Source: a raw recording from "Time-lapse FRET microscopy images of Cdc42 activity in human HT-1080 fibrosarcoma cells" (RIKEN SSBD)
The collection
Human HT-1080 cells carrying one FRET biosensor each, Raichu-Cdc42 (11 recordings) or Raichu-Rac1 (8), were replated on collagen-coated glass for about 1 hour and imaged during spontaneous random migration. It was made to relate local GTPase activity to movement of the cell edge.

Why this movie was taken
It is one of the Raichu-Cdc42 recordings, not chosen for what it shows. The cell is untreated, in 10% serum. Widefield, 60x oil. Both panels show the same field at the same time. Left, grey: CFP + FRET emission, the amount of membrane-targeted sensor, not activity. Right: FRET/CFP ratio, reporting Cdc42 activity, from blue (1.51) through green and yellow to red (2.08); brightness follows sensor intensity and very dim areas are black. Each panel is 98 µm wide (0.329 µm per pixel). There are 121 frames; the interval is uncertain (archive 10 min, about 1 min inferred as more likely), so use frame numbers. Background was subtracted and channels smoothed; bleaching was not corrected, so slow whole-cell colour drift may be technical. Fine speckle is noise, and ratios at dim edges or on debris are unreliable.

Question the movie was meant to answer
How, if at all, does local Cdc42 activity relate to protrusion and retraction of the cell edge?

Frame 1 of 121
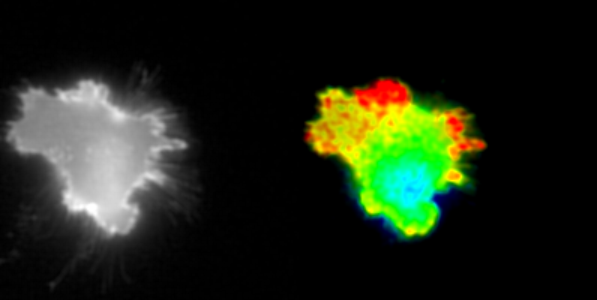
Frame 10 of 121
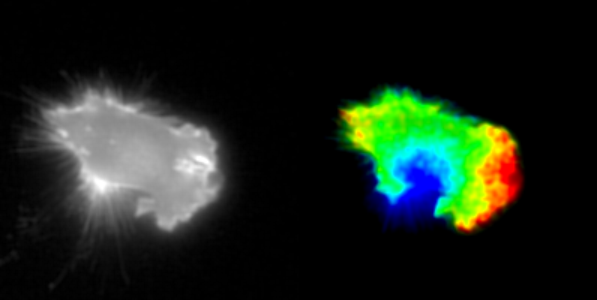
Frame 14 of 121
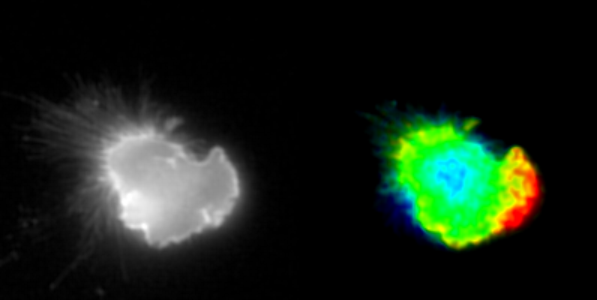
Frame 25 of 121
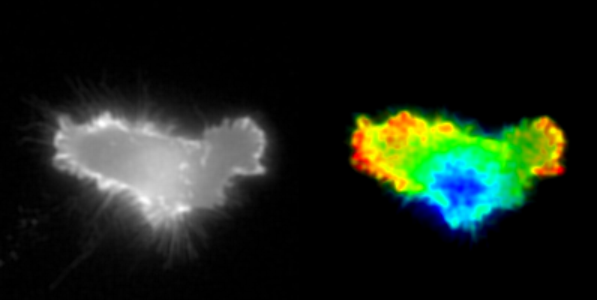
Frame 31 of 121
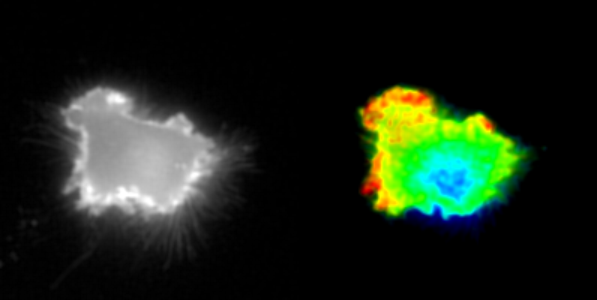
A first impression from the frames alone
The dominant Cdc42 front seems to circle the cell in one direction for about four to five turns, instead of reversing at random. Seen in frames: read as a sequence, the dominant active sector goes top (1–4), right (7–14), lower (18), left (21–25), upper left (31), top (36–38), right (41), lower right (45), lower (48), left (51–52), top (56–59), right (62–64), lower (69–73), left (74–76), right (79–83), lower right to lower (86–90), lower left (93), left (97), top (100), right (107), lower (110–114). Nearly all steps run clockwise in the image. Several handovers show lateral spread in that sense: right lobe down the side (60–64), lower sheet up the left flank (89–93), left to top (97–100), top to right (100–105). The trailing end dims in the same order at 105–106, flank before top. Exceptions: coexisting fronts at 18–25 and 110–114, a local backward shift on the left flank at 48–51, a nearly direct left-to-right switch at 76–79 that mostly skips the top, and a backward shift at 114–121. The notes called many of these steps reversals. From established knowledge, excitable actin and Ras/PI3K systems can carry lateral waves around the cell edge. A persistent handed circulation of Cdc42 activity in a freely migrating fibrosarcoma cell would be less expected. Inference: activation may spread along the rim while a refractory or inhibitory zone behind it blocks the return. An orbiting front would also explain the long path (about 200 µm) and small net displacement (about 27 µm) reported in the summary.

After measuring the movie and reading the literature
One cell's active edge moved mostly clockwise
In 1 of 4 cells examined, the patch of active Cdc42 and the bulging edge moved round the cell mostly clockwise, about two and a half net turns with reversals and many jumps between neighbouring lobes, and whether the one-way bias exceeds chance depends on the test used.

In 1 of 4 HT-1080 cells, the high-Cdc42 zone and the protruding edge moved round the rim mostly clockwise. First, what counts against the finding as written. Net winding is about 2.5 turns, not 4-5, with anticlockwise runs at frames 14-29 and 75-82. Two-thirds of it comes from jumps between lobes, some near 180 degrees and so of ambiguous sense. Achiral surrogates with the same spectrum often wind as far (p about 0.2; asymmetry p 0.07-0.09; longest run p 0.48). Finer spatial harmonics show no clockwise excess. Three other cells show no clear sustained circulation, although cell11 carries a weak clockwise residual (winding p 0.04, longest run p 0.007, other measures not significant).

What remains is real movement along the edge. The rim correlation peak shifts about 15 degrees per frame, and activity returns to a site after about 24 frames. Of 10 handovers 8 are clockwise; of 9 sliding lobes 8 are clockwise. Randomly re-placing lobes leaves less asymmetry than observed (p 0.005-0.010), though similar winding (p 0.30-0.35). Lateral spreading is visible at 56-68 and 89-107. Edge velocity, independent of the FRET ratio, winds with it, and interior texture does not rotate (sum -4 degrees). The smoothed result survives nine mask and rim settings. Averaging into one angular harmonic could exaggerate smoothness, which is why the jumps are counted separately; missing frames cannot be excluded.

Is one sense preferred? The answer depends on the null. If blocks of 8-12 frames choose their sense independently, asymmetry is unlikely by chance (p <0.002) while winding is borderline (0.06-0.09). If a front simply keeps its direction for long, as the spectrum-matched null allows, it is not. With one cell and two long runs this cannot be settled.

Protrusion sits about 42 degrees ahead of activity in clockwise frames and 52 degrees on the other side in the few anticlockwise frames, as a lag of about 2 frames predicts. Cause, refractoriness and whether Cdc42 drives or follows are untested; mechanical handover fits equally. Orbiting is not needed for a long path and small displacement, since cell01 shows both without it.

The nearest paper opened, PMC4669460, already reports wave-like lateral propagation of protrusion in randomly migrating HT-1080 cells, using a left-right symmetric response function; I found no circulation in the text, and its figures were unavailable. Related peripheral waves are known in Dictyostelium. What is left is one cell with a mostly one-way circuit of Cdc42 activity and protrusion: a new case of a known lateral wave, with handedness unproven.

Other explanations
1) Cell-specific, self-sustaining handed circulation with a refractory tail, ~0.2. For: CW resumes after both interruptions; ~24-frame return; negative site autocorrelation at 8-16 frames; block-mirror nulls. Against: CCW runs, spectrum-matched nulls, not clear in 3 other cells. Refractoriness was not measured; low activity behind a front also fits retraction.
2) Random relocation of separate lobes, ~0.1 as full account. For: jumps supply two-thirds of the winding, and winding alone cannot reject it (p 0.30-0.35). Against: asymmetry p 0.005-0.010. It explains the over-count.
3) Mechanical handover (volume conservation or tension frees the neighbouring edge, Cdc42 follows). For: protrusion leads activity; flank collapses at frames 13-14 and 41. Not separable from signalling-led spread here; compatible with the best explanation, so no separate share.
4) Artefact, ~0.05. Against: velocity, which does not use the ratio, winds too; smoothed result stable across masks and rims. Whole-body rotation was tested on interior texture: median 0, sum -4 deg over 120 steps (median correlation 0.52; a 10-deg control shift was recovered). A dropped frame cannot be ruled out.

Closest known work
NEAREST, opened: PMC4669460. Same dataset; lateral wave-like protrusion in randomly migrating HT-1080 cells. Left as new: one cell in which Cdc42 activity and protrusion make 2.5 net turns mostly one way; no such directed winding was found in its readable text.
PMC6432713 (opened by passages): Ras-GTP/PIP3 waves travelling along the periphery of Dictyostelium, an excitable system with refractory period. Differs: amoeba, latrunculin plus caffeine, other molecules.
PMC7929972 (opened by passages): GTPase-actin models with travelling and spiral waves on a deforming cell. Theory only.
PMC10553818 (opened by passages): neutrophil-like cells; imposed one-sided PI3K stimulation gives continuous clockwise or anticlockwise turning. Differs: imposed, Rac/PIP3.
PMC7380942 and PMC3305346 (search openings only, not opened): RhoA/Rac1 propagating waves; lateral shape waves in Dictyostelium.
PMC6705860 (opened for rotation/handedness words only, no match): actin waves in microglia.
PMC3613623 (recalled as a lead): not available.

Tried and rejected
- 4-5 turns: rejected, 2.5 net.
- Smooth continuous orbit: rejected; jumps give 1.64 of 2.44 turns.
- Purely random lobe placement: disfavoured by asymmetry (p 0.005-0.010), not by winding (p 0.30-0.35).
- Mask or rim-width artefact: rejected for smoothed phase. Whole-body rotation: not seen.
- Orbiting as the reason for long path and small displacement: cell03 path 177, net 25 um with heading winding +2.1; but cell01 path 171, net 11 um with winding 0.05. Cell09 and cell11 heading also winds +1.5 with larger net displacement (43, 47 um). Orbiting is not required.
- Test limits: artificially rotated kymographs of 3 cells were all found by winding (p 0.001, 0.02, <0.002), but asymmetry missed cell01 (p 0.73) and was 0.058 in cell09. The standing-pattern null was uninformative.
- Not run: refractoriness, causality, other recordings, image mirroring.

